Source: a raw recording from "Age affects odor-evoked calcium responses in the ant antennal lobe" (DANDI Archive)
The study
The authors image odour-evoked calcium signals in the antennal lobe of living clonal raider ants (Ooceraea biroi) and ask whether odour coding differs between ants about two weeks old (nurse-like) and two months old (forager-like). Ants received five general odorants, two alarm pheromones or paraffin oil solvent; odours were at 3% or 48%.

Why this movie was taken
It is one recording of that collection, not chosen for what it shows: a 60-day-old worker given 48% isopropanol, a general odorant, triggered from 2.4 to 7.4 s. GCaMP6s (brighter when calcium rises) is in Orco-positive olfactory sensory neurons, whose axons end in the glomeruli. Right antennal lobe, two-photon; up lateral, right anterior, though the picture may be rotated or mirrored. Top row: mean of 4 planes 25-70 µm deep; bottom: 4 planes 85-130 µm deep. Left: fluorescence, contrast set per row. Right: dF/F against the first 3 volumes (dark grey no change, brighter a rise, black a fall). 40 volumes, 1.21 s apart, 0 to 47.18 s; 0.385 µm per pixel. Only 8 of 33 planes are used, so some glomeruli are missed. Planes were aligned in x and y only; depth shifts can cause flicker or mottling, and bleaching slow dimming.

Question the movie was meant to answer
Does fluorescence in this older ant's antennal lobe change around the isopropanol stimulus, and if so where, when and in which direction?

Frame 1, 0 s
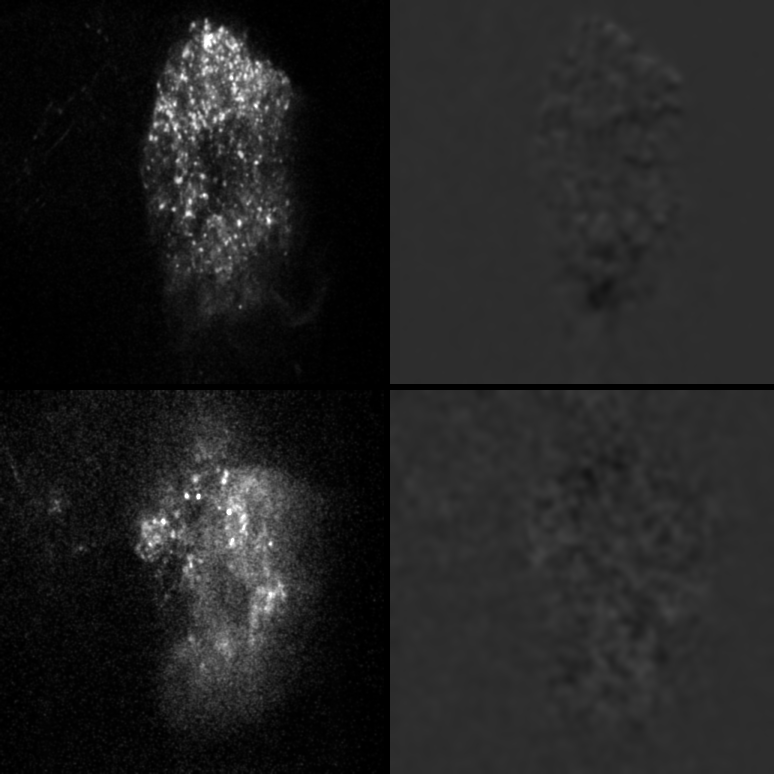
The sensory axon terminals in this ant's antennal lobe are at rest, before any isopropanol has been triggered. Each belongs to an olfactory neuron whose cell body sits in the antenna, where an odorant receptor paired with Orco forms an odour-gated cation channel. In insects generally, neurons sharing a receptor converge on one glomerulus, so spikes arriving there open calcium channels in the terminals and drive transmitter release onto projection neurons and local interneurons. GCaMP6s here reports that presynaptic calcium only, not the activity of those partners. The isopropanol pulse asks which glomeruli this general odorant recruits in a forager-aged worker.

The superficial lobe is packed with bright puncta, densest laterally, which are probably axonal varicosities or concentrated indicator; resting brightness reflects indicator amount and axon density as well as calcium. Deeper, a few terminal clusters resemble individual glomeruli within a hazier neuropil, blurred by scattering tissue.

The dF/F is close to zero at both depths, as expected for a volume that helps define its own baseline. A small dip at the medial end of the superficial lobe could be a slightly lower resting calcium level in those axons, but a depth shift in dim tissue explains it equally well.

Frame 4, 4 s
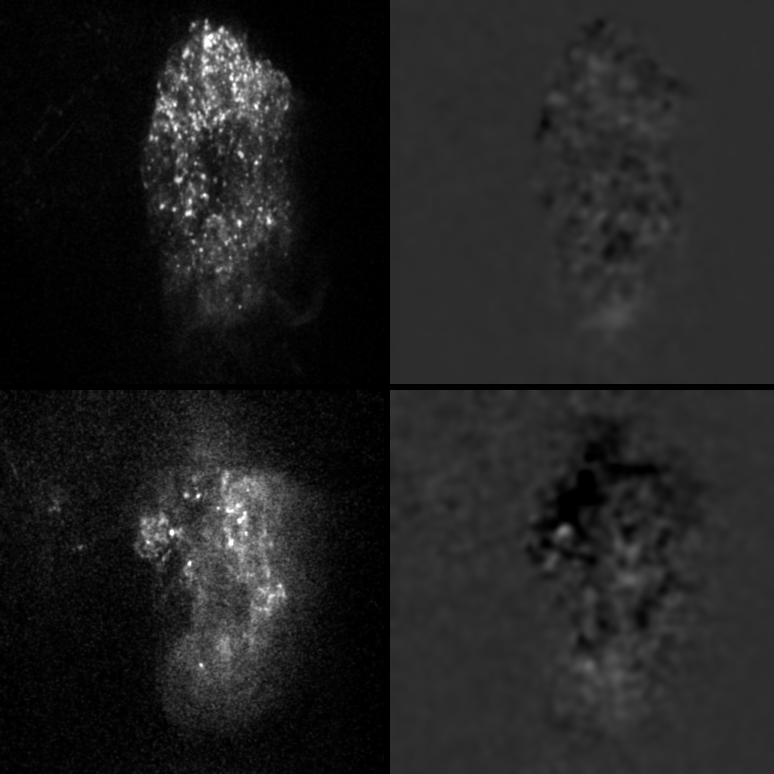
The lobe has probably moved about a second after the isopropanol trigger, so a calcium response cannot yet be separated from displacement. In the deep lobe, dF/F falls steeply along the lateral edge, while small rises and falls lie side by side through the middle. The terminals themselves look rearranged: some lateral puncta fade or shift, and new ones appear beside the edge cluster and near the medial end. Different axons sliding into the planes would do this. Muscle contraction or haemolymph pressure could push the brain, perhaps as the ant reacts to the odour.

Inhibited receptor neurons, or GABAergic inhibition of their terminals, could lower presynaptic calcium, but should dim terminals in place rather than replace them. The superficial lobe is only mildly mottled. Its medial end brightened slightly as the trigger arrived, reversing the earlier dip, which favours depth shift there. A weak, diffuse medial rise deeper down is ambiguous; no glomerulus stands out as activated.

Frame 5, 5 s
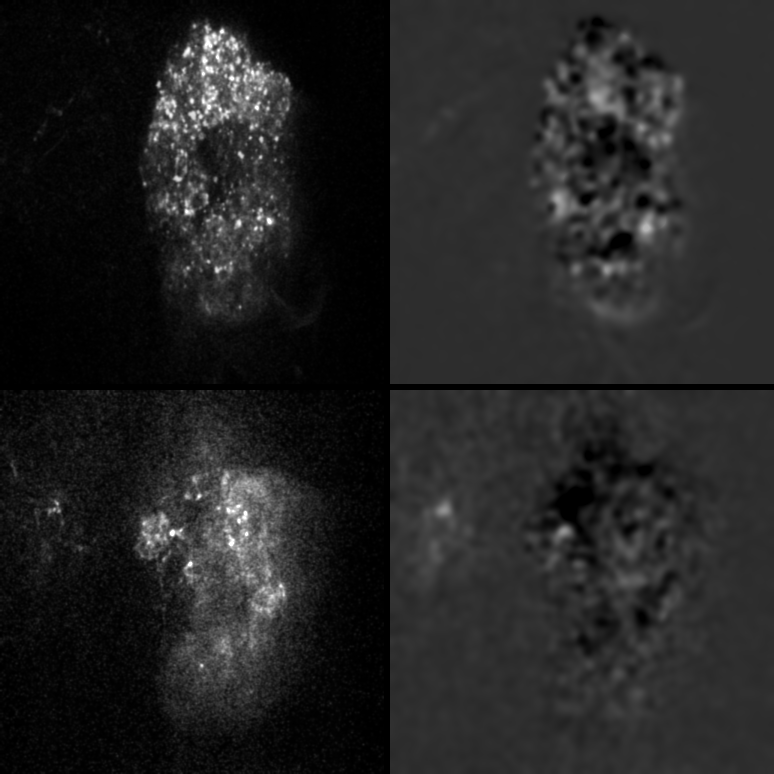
The first olfactory receptor terminals are probably responding to isopropanol, about 2.4 s after the trigger, while the lobe is being displaced at the same time. Between 4 and 5 s a patch in the lateral third of the superficial lobe jumps from near rest to about 40% above it, and another at the posterior edge does the same. Each is roughly 15 µm across, a plausible size for a glomerulus, as expected if calcium enters the terminals of one receptor type together. The same two sites brighten during the pulse in this ant's other isopropanol recording, and the lateral one again with ethanol, so chance displacement is unlikely to explain them. Fine labelled processes posterior to the lobe also rise by about half without changing place, which suggests calcium rather than refocusing.

Movement explains much of the rest. Elsewhere the superficial lobe becomes a mosaic of rises and falls as puncta vanish and appear, and its axon-poor middle widens into a fall. Several glomeruli show as rings, consistent with receptor axons that end in the outer layer, as in bees and hornets (PMC4148592, PMC5469875). At depth the lateral fall persists, with no clear glomerular rise.

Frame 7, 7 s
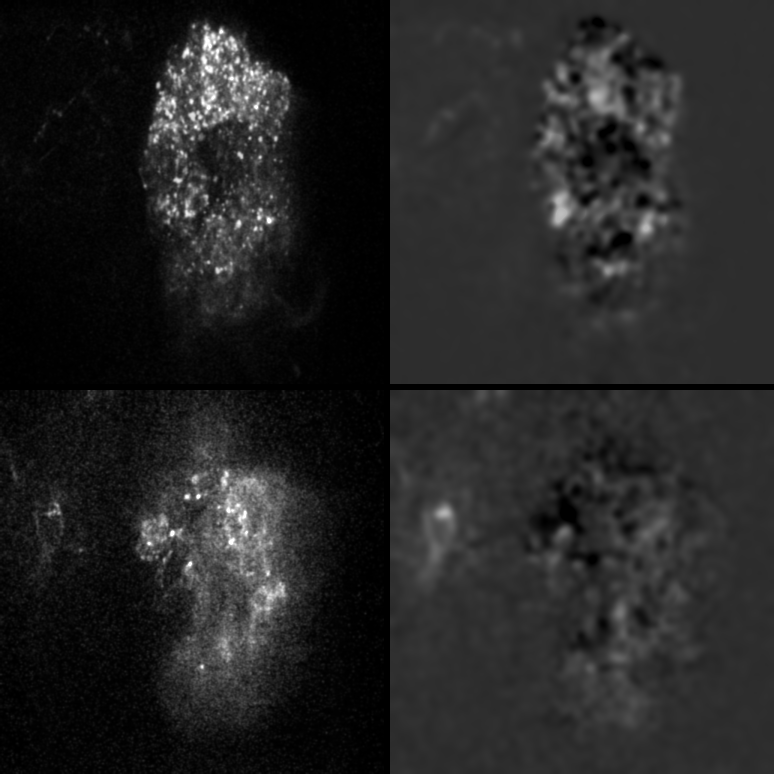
The receptor terminals keep gaining calcium as the isopropanol trigger nears its end, and the response now stands out from the displacement. The posterior patch climbs steadily, from about 43% above rest at 5 s to 66%, while the lateral patch has already levelled off near 50%. Different onset slopes would fit different receptor types, though displacement may distort both. GCaMP6s accumulates signal during continued spiking, so a rise that builds through the pulse is expected. Superficial fluorescence averaged over the whole lobe is also up by about 9%, more than movement alone should give if it mainly exchanges bright and dim terminals.

The loop of fine processes posterior to the deep lobe stays at about 70% above rest and the dim tissue around it roughly doubles. It keeps its position, so calcium in these neurites fits better than entry into focus; their identity is unclear.

The surrounding superficial mosaic still reflects a shifted plane, and the deep lateral fall shrinks by half as the tissue settles. The posterior patch has partly rearranged, so its exact size is uncertain. An odour response should now decay smoothly, without stepping when the lobe moves.

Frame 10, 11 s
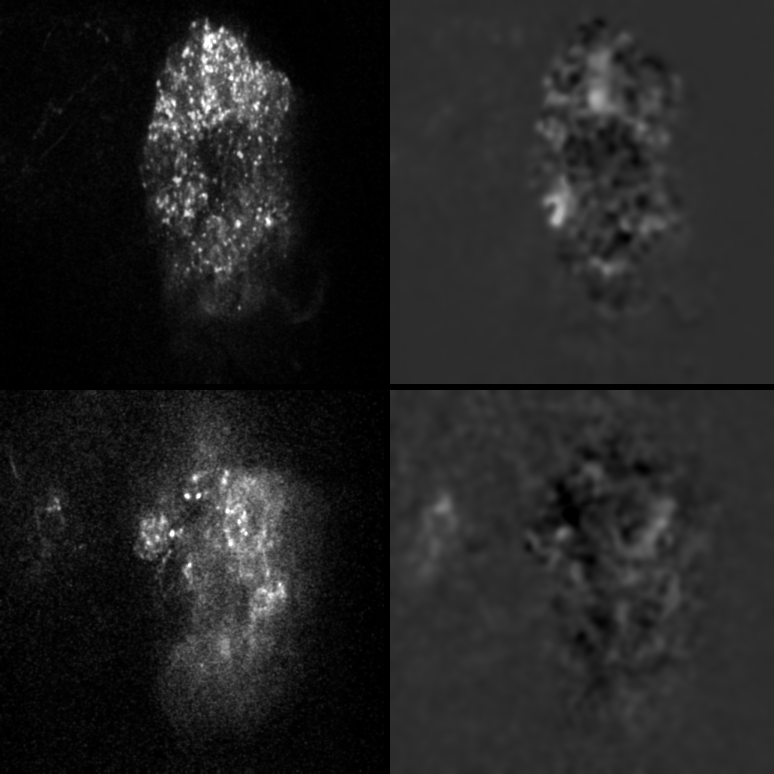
The receptor terminals are still loaded with calcium 3.5 s after the isopropanol trigger ended, and their response is beginning to fade at different rates. The lateral patch slips only slightly, to about 46% above rest, and the posterior patch, now hook-shaped, holds near 62%. The processes posterior to the lobe fall faster, from about 70% to 52%, and the dim tissue around them declines with them. GCaMP6s alone typically loses much of its signal within a few seconds, so the slow fade suggests that odour lingers or that the neurons keep firing; fly receptor axons can also hold calcium up after an odour ends (PMC5960692).

Displacement persists beneath this. Much of the superficial mosaic softens as the tissue moves partway back, but the axon-poor middle still reads as a fall. Deep lateral terminals rise briefly about 20% above rest at 8 s and then fall back; they lie in the region most disturbed by movement, so a response there is only possible.

At depth a crescent of terminals strengthens mainly after the trigger, along the anterior side of a ring with a lower interior. A shifted glomerular rind explains that paired change more simply than late calcium entry.

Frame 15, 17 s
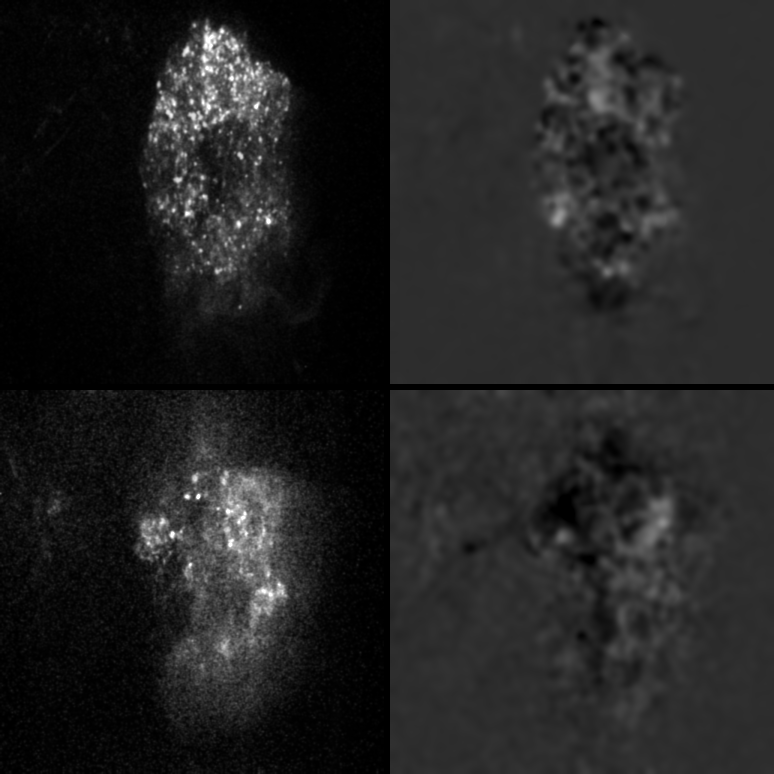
The isopropanol response is decaying in the sensory terminals 4 to 10 s after the trigger ended, while the lobe stays close to one displaced position. The posterior patch falls from about 62% to 41% above rest and shrinks from a hook to a small spot. The lateral patch falls from 46% to 32% but remains a smooth rise, and a weaker posterolateral rise is gone. The processes posterior to the lobe return almost to rest. These declines are gradual, although the surrounding pattern of puncta hardly changes over the same seconds, so falling presynaptic calcium explains them better than tissue sliding through focus. The terminals probably outlast the posterior processes because odour or firing persists in some receptor types, though differences in calcium clearance would look similar.

The rest of the superficial lobe keeps its mosaic, including the fall in its axon-poor middle, which points to a lasting offset in depth.

At depth the crescent does the opposite, filling in slowly while the lateral fall persists. Receptor neurons driven by a 5 s pulse would rarely gain calcium this late, so a glomerular rind lying differently in the planes fits better. The medial rims flicker between volumes and carry no clear trend.

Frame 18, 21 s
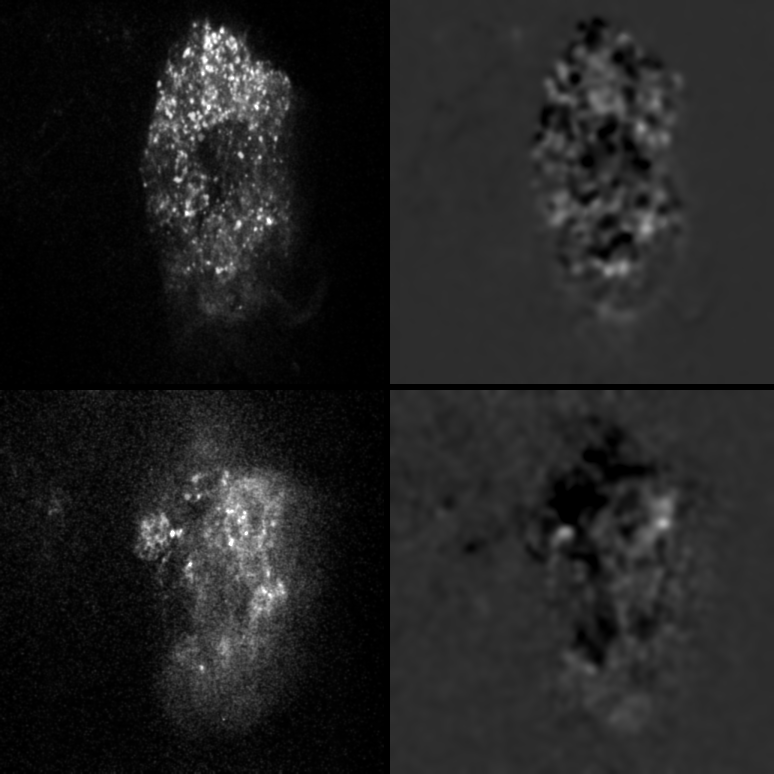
The ant's antennal lobe is probably jolted again about 13 s after the isopropanol trigger ended, displacing the superficial terminals more sharply than at any time since the first seconds of the response. The shift comes in steps: a partial one at 18 s, a relaxation at 19 s, then a larger one at 21 s. Both depths change together. The superficial mosaic sharpens into close rises and falls, its axon-poor middle widens, and its medial fall becomes a thin rising arc. Deeper, the lateral fall spreads, and a new medial fall borders a diffuse rise.

Receptor neurons adapting or rebounding would not redraw both depths this way. Movement this late also shows that the lobe can shift without a fresh odour pulse; muscle or haemolymph pumping may act spontaneously.

The jolt tests the odour response, and the response passes. The lateral and posterior patches both remain about 25% above rest, and neither steps up or down sharply as their neighbours rearrange, although the posterior one is now hard to pick out by eye. A slowly decaying calcium signal predicts this. The deep crescent also persists, which fits a lasting offset or sustained calcium, but its late growth argues against a simple response to the pulse.

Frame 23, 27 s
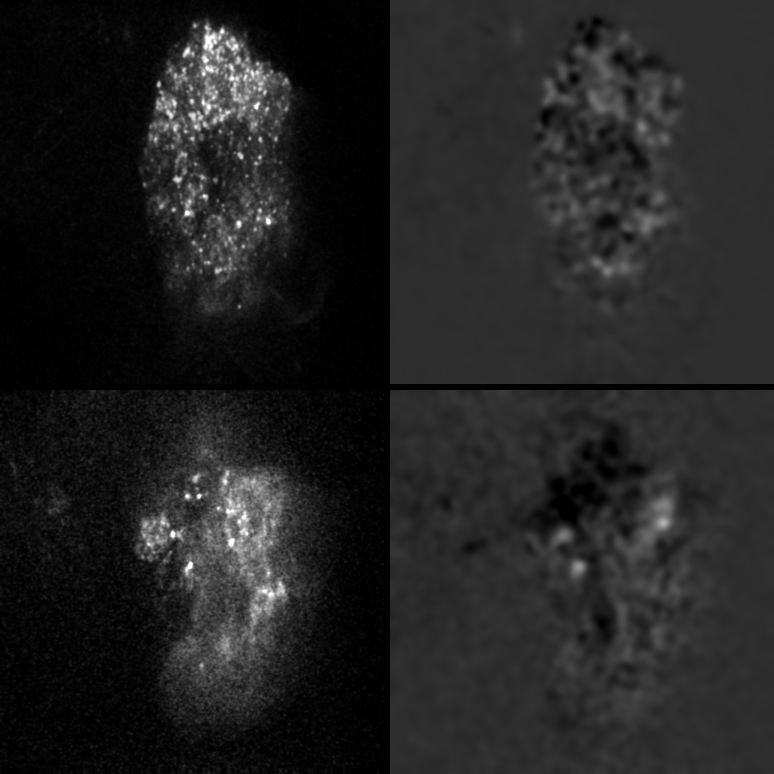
The ant's antennal lobe is probably settling back from the jolt, while a weak remnant of the isopropanol response persists almost 20 s after the trigger ended. The superficial mosaic loses contrast over the first 2-4 s as its terminals partly regain their earlier arrangement. It does not return to baseline, so some lasting offset probably remains. At depth the medial fall shrinks, while the lateral fall eases by 23-24 s and then deepens again, suggesting that the tissue is still shifting.

The lateral and posterior superficial patches hold near 22% above rest, less than half their peaks. Some of this may be residual calcium and some the offset, since neither falls further over these seconds.

The deep crescent barely changes as its surroundings relax and shift. A lasting change in which rind is sampled would explain this; persistently raised presynaptic calcium is possible, but its growth after the trigger still counts against a simple response to isopropanol.

A single punctum medial to the deep posterior cluster brightens clearly at 27 s. It is probably one varicosity entering focus, since activating a receptor type should recruit its whole glomerulus.

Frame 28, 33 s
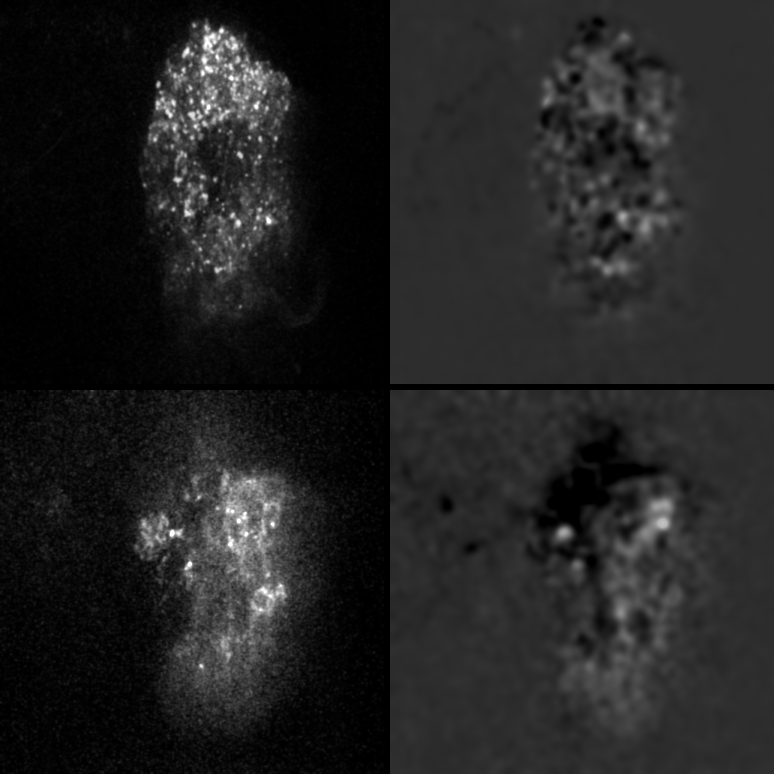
The ant's antennal lobe has not settled, as I suggested at 27 s; its terminals are probably being displaced in repeated brief jolts more than 20 s after the isopropanol trigger ended. At depth, a fall through the middle deepens at 28 s, then gives way within one volume to a diffuse medial rise. At 29 s the superficial mosaic sharpens for a single volume, about as strongly as when the odour arrived, and softens again. The diffuse rise also appeared during earlier displacement, so it probably tracks which neuropil is sampled rather than odour.

This brief jolt does not bring the odour response back. The lateral and posterior patches keep fading slowly through it, to about 20% and 10% above rest, so displacement alone does not produce their earlier rise.

By 33 s an anterior cluster of deep terminals has opened into a ring around a dim centre, as expected if the plane now cuts through a glomerulus rather than its cap. The lateral fall extends toward the anterior side as lateral puncta fade. The punctum that brightened medial to the posterior cluster dims again while its lateral neighbour stays bright, supporting single varicosities moving through focus. The deep crescent strengthens again, to about 40% above rest.

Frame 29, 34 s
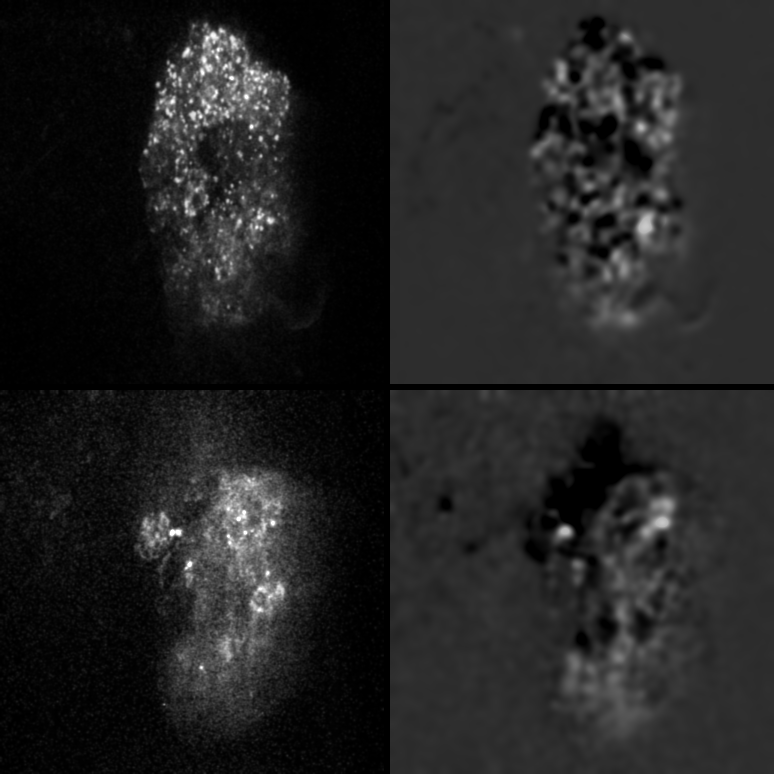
The ant's antennal lobe is probably jolted again about 27 s after the isopropanol trigger ended, moving other sensory terminals into the planes within one 1.2 s volume. This is the largest change of superficial pattern so far. The mosaic jumps to strong, closely spaced rises and falls, with new falls along the posterolateral edge and around the axon-poor middle. Puncta posterior to that gap now form a clearer ring, and the medial end changes from a weak fall to a diffuse rise as more terminals appear there. The fine curved process just beyond the lobe's anteromedial edge also shifts slightly.

One compact anteromedial spot brightens strongly, to about 60% above rest. It also rose with the displacement at 5 s and 29 s, so it follows movement rather than odour. The lateral and posterior patches behave differently: even this jolt leaves them low and near their fading course, which supports calcium entry as the source of their rise during the pulse.

At depth the change is milder. The lateral fall deepens, the crescent now borders a darker interior, and the anterior cluster's ring sharpens, as expected if glomerular rinds are being cut differently.

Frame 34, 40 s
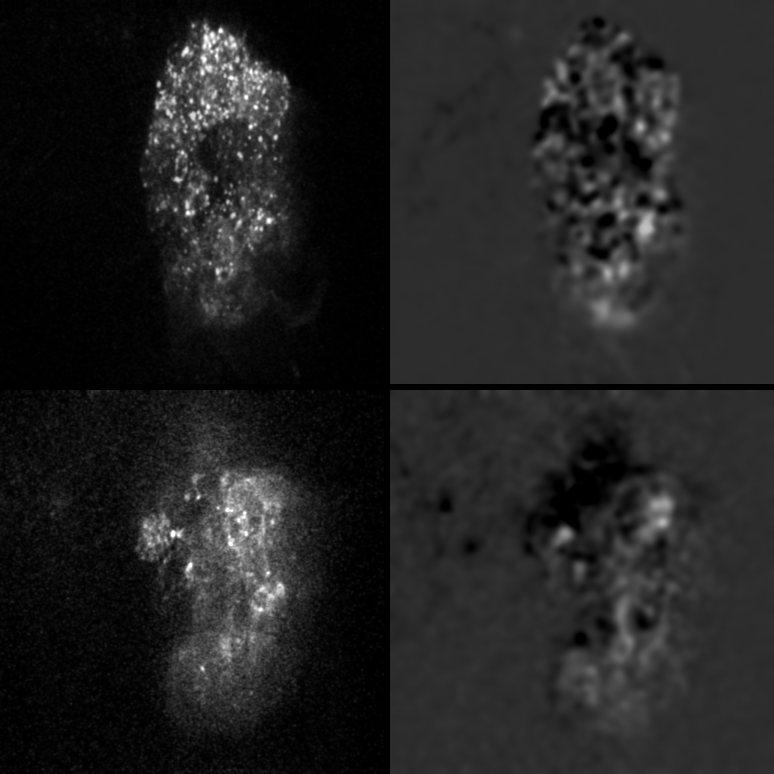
The sensory terminals are probably held near the position left by the 34 s jolt, now 33 s after the isopropanol trigger ended, with small movements on top. The anteromedial superficial spot supports this: it jumped up within one volume and has stayed bright for 6 s, only slightly reduced. A brief spontaneous burst should have decayed visibly by now, so an offset, or less likely prolonged firing, fits better.

The diffuse medial rises weaken at both depths by 36 s and return over the next few seconds, the superficial one by 38 s and the deep one by 39 s, as expected if the medial end rocks through the planes. Deeper, the anterior ring of terminals fills back in, and lateral puncta lost earlier partly reappear as the lateral fall softens, suggesting partial return toward the starting depth. The superficial ring posterior to the axon-poor middle also becomes less distinct.

The deep crescent contracts to a compact patch, so it too depends partly on which rind is sampled. The odour response has almost run out: the posterior patch is back near rest and the lateral one within about 10% of it, although the tissue is still displaced. That separates the two signals again.

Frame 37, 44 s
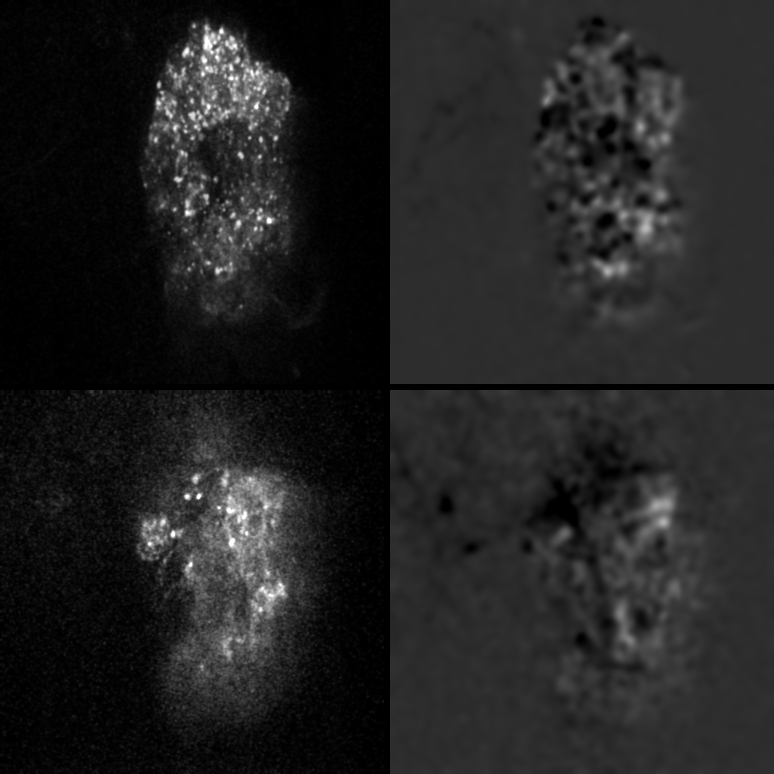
The ant's antennal lobe is probably moving partway back toward its starting depth, about 36 s after the isopropanol trigger ended. The deep lateral fall is largely unchanged to 42 s, then shrinks abruptly by 44 s as bright puncta reappear beside the lateral edge. Such recovery rules out bleaching as the main cause of that fall. Release from inhibition could restore presynaptic calcium, but separate varicosities returning within one volume fit refocusing better.

The medial end follows a different course: its superficial rise fades from 41 s, while the deep one peaks at 41 s and is mostly gone by 44 s. Tilting or uneven tissue movement could explain this mismatch. The anteromedial superficial spot also dims as the surrounding mosaic softens, so the 34 s offset is easing rather than held.

The deep crescent remains bright and streaky, so recovery is incomplete. Lasting calcium elevation there cannot be excluded, but nothing links it to isopropanol.

